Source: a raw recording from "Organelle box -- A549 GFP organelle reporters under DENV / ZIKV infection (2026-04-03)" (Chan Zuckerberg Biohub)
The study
Live A549 human lung adenocarcinoma cells, each well carrying one of six GFP-tagged organelle markers, were imaged in 3D every 6 h on a spinning-disk confocal in two uninfected wells, one Dengue-virus well and one Zika-virus well. The collection allows organelles to be compared across these conditions over time.

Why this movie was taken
It is one of 8 fields from the Dengue well (C1) for this marker; it was not chosen for what it shows. Left panel: GFP-tagged LAMP1, a lysosome marker, as the archive's maximum projection (may not span the full cell depth), reduced in size, gamma 0.7; the brightest parts can saturate. Right panel: label-free phase of the same field, one plane, reconstructed from brightfield. Scale 0.352 µm per pixel. Only 4 frames, at 0, 6, 12 and 18 h after the first; filming began a few hours after virus was added, exact delay and dose not given. No channel reports which cells are infected. Cells can move, divide or detach unseen between frames. Contrast is fixed; bleaching, drift and focus are uncorrected. Fields of one well may overlap and are not independent replicates.

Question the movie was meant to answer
Do the distribution and brightness of the LAMP1 signal, and the shape and number of cells, change over 18 h in a Dengue-exposed well, and if so how?

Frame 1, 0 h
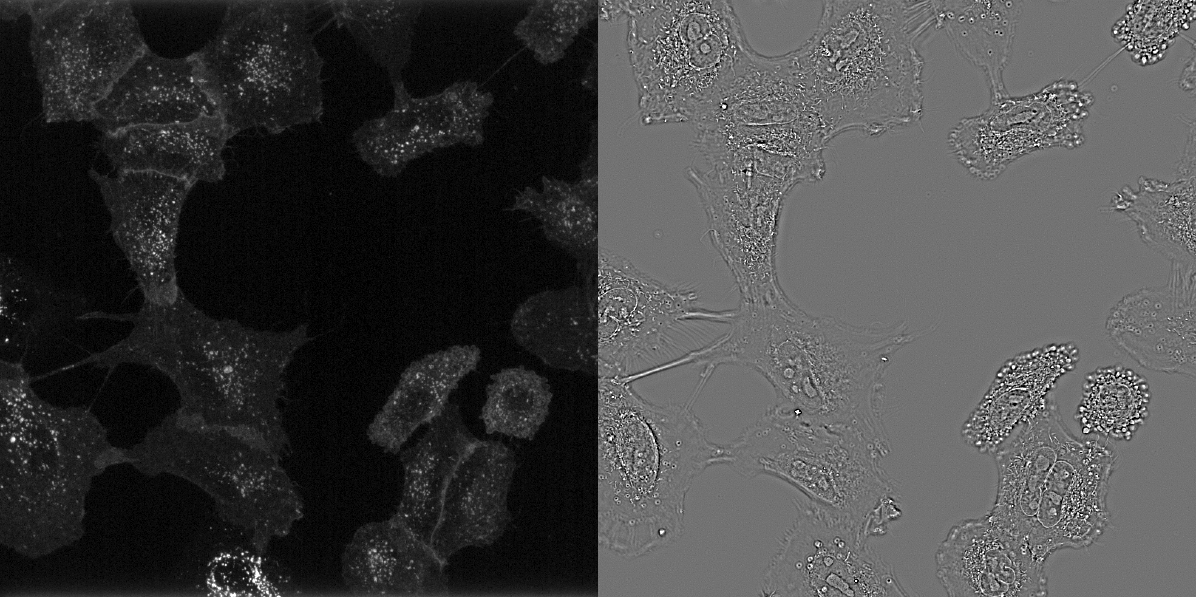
These are A549 lung epithelial cells carrying GFP-tagged LAMP1, a heavily glycosylated protein of the late endosome and lysosome membrane. Newly made LAMP1 leaves the Golgi and reaches lysosomes directly or, for much of it, by way of the plasma membrane (PMC13193097), so a minor surface pool is expected. Motors move lysosomes between the cell centre and periphery as nutrients and stress change (PMC8938454). Dengue virus crosses this system: in other work it enters by endocytosis, fuses in acidified endosomes, then replicates on remodelled ER, with autophagy and lysosomes also drawn in. The movie asks whether lysosome distribution, LAMP1 level or cell survival shifts over 18 h.

At this first time point, already hours after virus was added, most cells are well spread and attached, in loose groups covering about half of the field. Their lysosomes are discrete puncta, denser around the nucleus in many cells, while fainter LAMP1 outlines the edges and contacts of neighbours, probably the surface pool, brightened where membranes overlap. One cell at the lower edge has far brighter puncta crowded around its nucleus, yet its spread margin carries much less LAMP1 than its neighbours' margins. More expression alone should raise both, so this cell probably also differs in how it sorts or turns over LAMP1. A few cells are compact with beaded, bleb-like margins, which could mean stress, early death or incomplete spreading. Nothing here shows which cells are infected.

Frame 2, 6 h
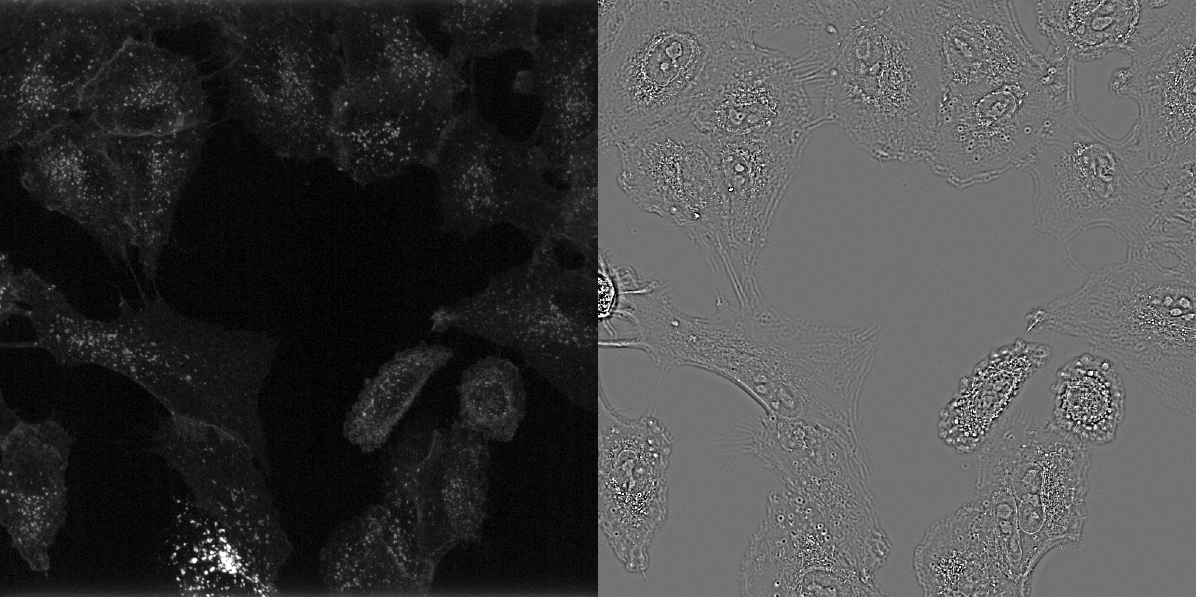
The A549 cells are mainly moving and rearranging their contacts, with no widespread death. The stacked column at the upper left has become a broader cluster. Two of its tapered cells are joined to the spread cell below only by thin strands, probably retraction fibres left as a wider contact was pulled apart. That lower cell, probably the same one, had its lysosomes beside and over the nucleus at 0 h; they now form a narrow band stretching away from one side of the nucleus, centred about 30 µm from it, with few in the broad lamella. This suggests microtubule-based repositioning as the cell polarises, which does not require infection.

At the upper right, well-spread cells occupy the area where beaded, compact cells lay, through spreading or arrival. The beaded pair at the lower right remain attached, which argues against rapid death. At the lower left a narrower cell with some marginal beads stands where a broad one lay, perhaps the same cell retracting. At the left edge a rounded cell hung on radiating fibres replaces a spread cell, probably by rounding up on its retraction fibres, either for mitosis or on the way to death.

LAMP1 puncta remain discrete, with no shared brightening; the very bright cell at the lower edge remains an outlier, its puncta now more widely spread.

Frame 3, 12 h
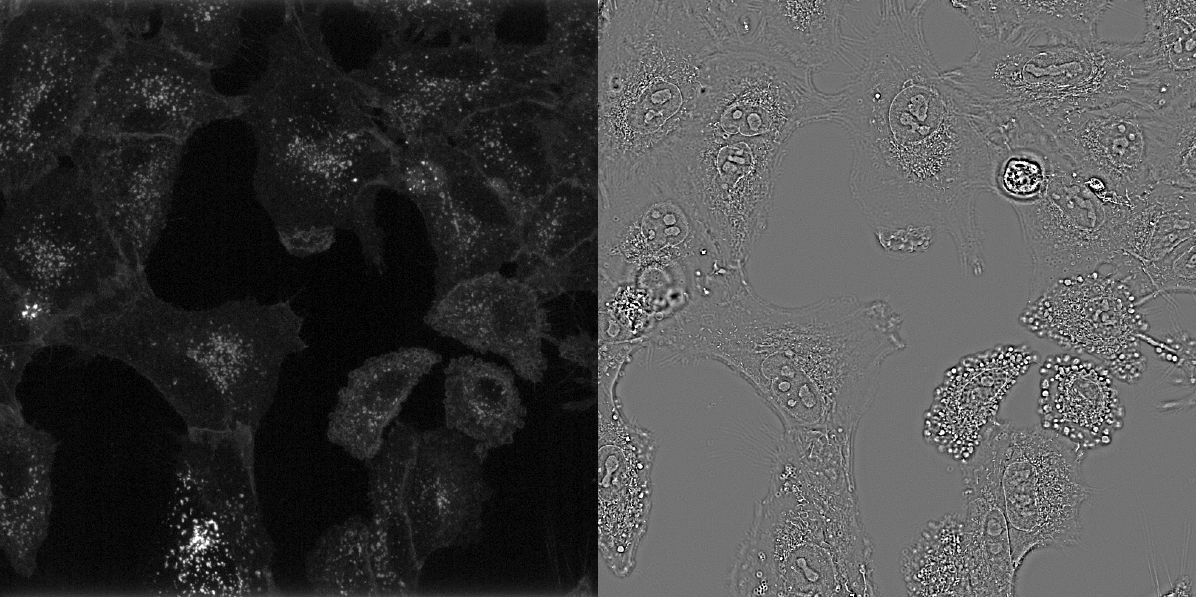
Much of the change is migration and polarisation into open space. The upper central cell has a broad lamella ending in a folded ruffle; LAMP1 there is sheet-like, so it probably marks surface membrane stacked in the projection. Its lysosomes lie between the nucleus and that front. The large cell below has drawn its earlier lysosome band back into a compact juxtanuclear cluster facing its own ruffled corner, half of the signal lying within about 9 µm of its centre. It was about as compact at 0 h, so this reverses the 6 h excursion and is not a new state. It fits dynein-driven transport toward a reoriented microtubule-organising centre, though virus or nutrient stress could also promote clustering.

A third beaded cell now joins the lower-right pair, probably the smooth tapered neighbour after contracting, and a cell at the lower edge has also turned beaded. They remain attached, suggesting cortical contraction rather than completed death; the hazier LAMP1 of the main three need mean only that a contracted, thicker cell stacks more membrane in the projection. A granular remnant with very bright puncta near the rounded cell's former site favours dying over mitosis. A refractile round body about 13 µm across among the upper-right cells, with bright LAMP1 puncta, may be another dying cell. Neither change identifies infection, and LAMP1 has not brightened across the field.

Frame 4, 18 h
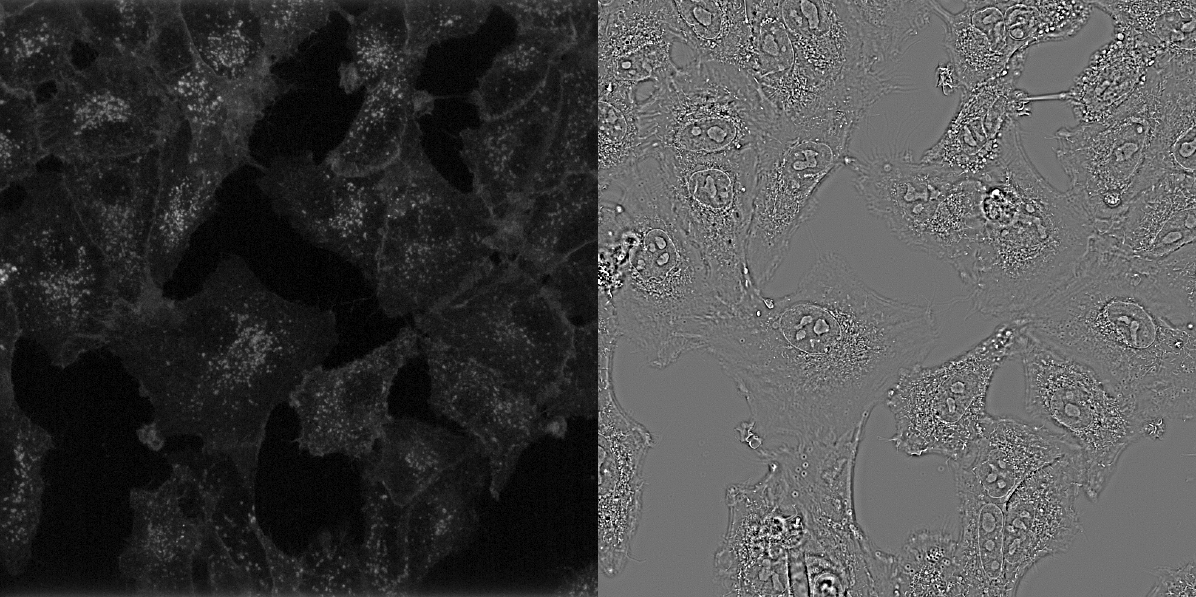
The A549 cells keep remodelling, and one has probably divided. Below the beaded trio's site, a cell with an elongated nucleus about 25 µm long at 12 h is replaced by two cells meeting at a new, straight LAMP1-lined border, one with a visibly smaller nucleus about 14 µm long. Each has its own compact lysosome cluster, as if the lysosomes were shared between daughters, though a newcomer is possible.

Where the three beaded cells sat, attached cells spread with smoother edges and discrete LAMP1 puncta, one keeping some granular contraction. If these are the same cells, which a 6 h gap cannot prove, their blebbing was reversible: transient contraction or incomplete spreading. Compact, rough-edged cells now appear at the upper right, two joined by a strand that could be a retraction fibre or a late division bridge.

The large cell has broadened and lost its ruffled corner. Its lysosome cluster is only about a quarter wider, so it may simply have relaxed with cell spreading. The refractile body, barely smaller, has lost its bright rim and much of its LAMP1 excess and overlies a spread cell, perhaps as a corpse being cleared.

The brightest LAMP1 cell is gone from the lower edge. Coarse refractile material there lacks its bright puncta, so it is not an obvious corpse; the cell may have left. Some upper-left puncta look coarser, but LAMP1 shows no field-wide brightening or redistribution.

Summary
LAMP1 marks late endosomes and lysosomes, which motors move along microtubules, plus a probable minor surface pool at edges and contacts. At 0 h, A549 cells lay in loose groups with discrete puncta. By 6 h, contacts had rearranged and one large cell's lysosomes had moved from beside its nucleus into a band reaching away from it. By 12 h they were back in a compact cluster facing a ruffled corner, and by 18 h the cluster was about a quarter wider as the cell broadened, consistent with transport coupled to changing shape and polarity. Two beaded, blebbing cells persisted from 0 to 12 h, joined by a third at 12 h; at 18 h smoother, spread cells occupied their place. Just below them, one cell probably divided between 12 and 18 h. A spread cell at the left edge was replaced by a rounded one at 6 h and a granular remnant at 12 and 18 h, and a refractile body appeared among the upper-right cells at 12 h, so a few cells probably died. Cells covered about half of the field at 0 h and about three quarters at 18 h, through some mixture of spreading, arrival and division.

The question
Partly: the movie describes change but cannot assign it to Dengue. LAMP1 stays punctate in all four frames, and its mean level over cell-covered area does not rise (about a tenth lower at 18 h than at 0 h). Some cells show tighter juxtanuclear clusters at 12 and 18 h, including the upper-left group at 18 h, but others remain dispersed, so I see no uniform redistribution. Cell shape changes between every pair of frames. Recognisable nuclei rise from roughly 17 to nearly 30 by manual count, despite a few likely deaths. Three fields from the two uninfected wells also filled in over 18 h without field-wide LAMP1 brightening, and they contain beaded cells and very bright cells too, so none of these features is specific to the virus. Infected cells are unidentified, and a few fields from one Dengue well cannot exclude a modest effect.

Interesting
Blebbing may be a long-lived but reversible state. The beaded cells stayed attached for at least 12 h, and smoother cells followed; a similar attached, beaded cell occurs in an uninfected well. Confidence is moderate for persistence and low for recovery. Imaging every few minutes with a membrane-integrity dye and caspase reporter, with and without ROCK inhibition, would separate contractility from death.

Neighbours may clear dead cells. The left-edge remnant carried bright LAMP1 at 12 h and lay against a spread cell at 18 h, while the refractile body lost its bright rim and much of its LAMP1 excess over another cell. Confidence is low, because a corpse could merely rest on top or lie out of focus. Confocal stacks of pH-sensitive labelled corpses added to LAMP1 cells would show whether they are engulfed and acidified.

A minority of cells may hold LAMP1 differently. The brightest cell had intense puncta but little LAMP1 at its margin, and uninfected fields show the same type, some present in all four frames. Brightness alone therefore need not kill, and its absence at 18 h may be departure. More efficient delivery from the surface or slower turnover could explain it; in other cells, losing Arl8b shifts LAMP1 from lysosomes to the surface (PMC13193097). Confidence is moderate for the pattern and low for the cause. Surface antibody labelling with total LAMP1 and a lysosomal protease probe, in bright and dim cells, would test this.

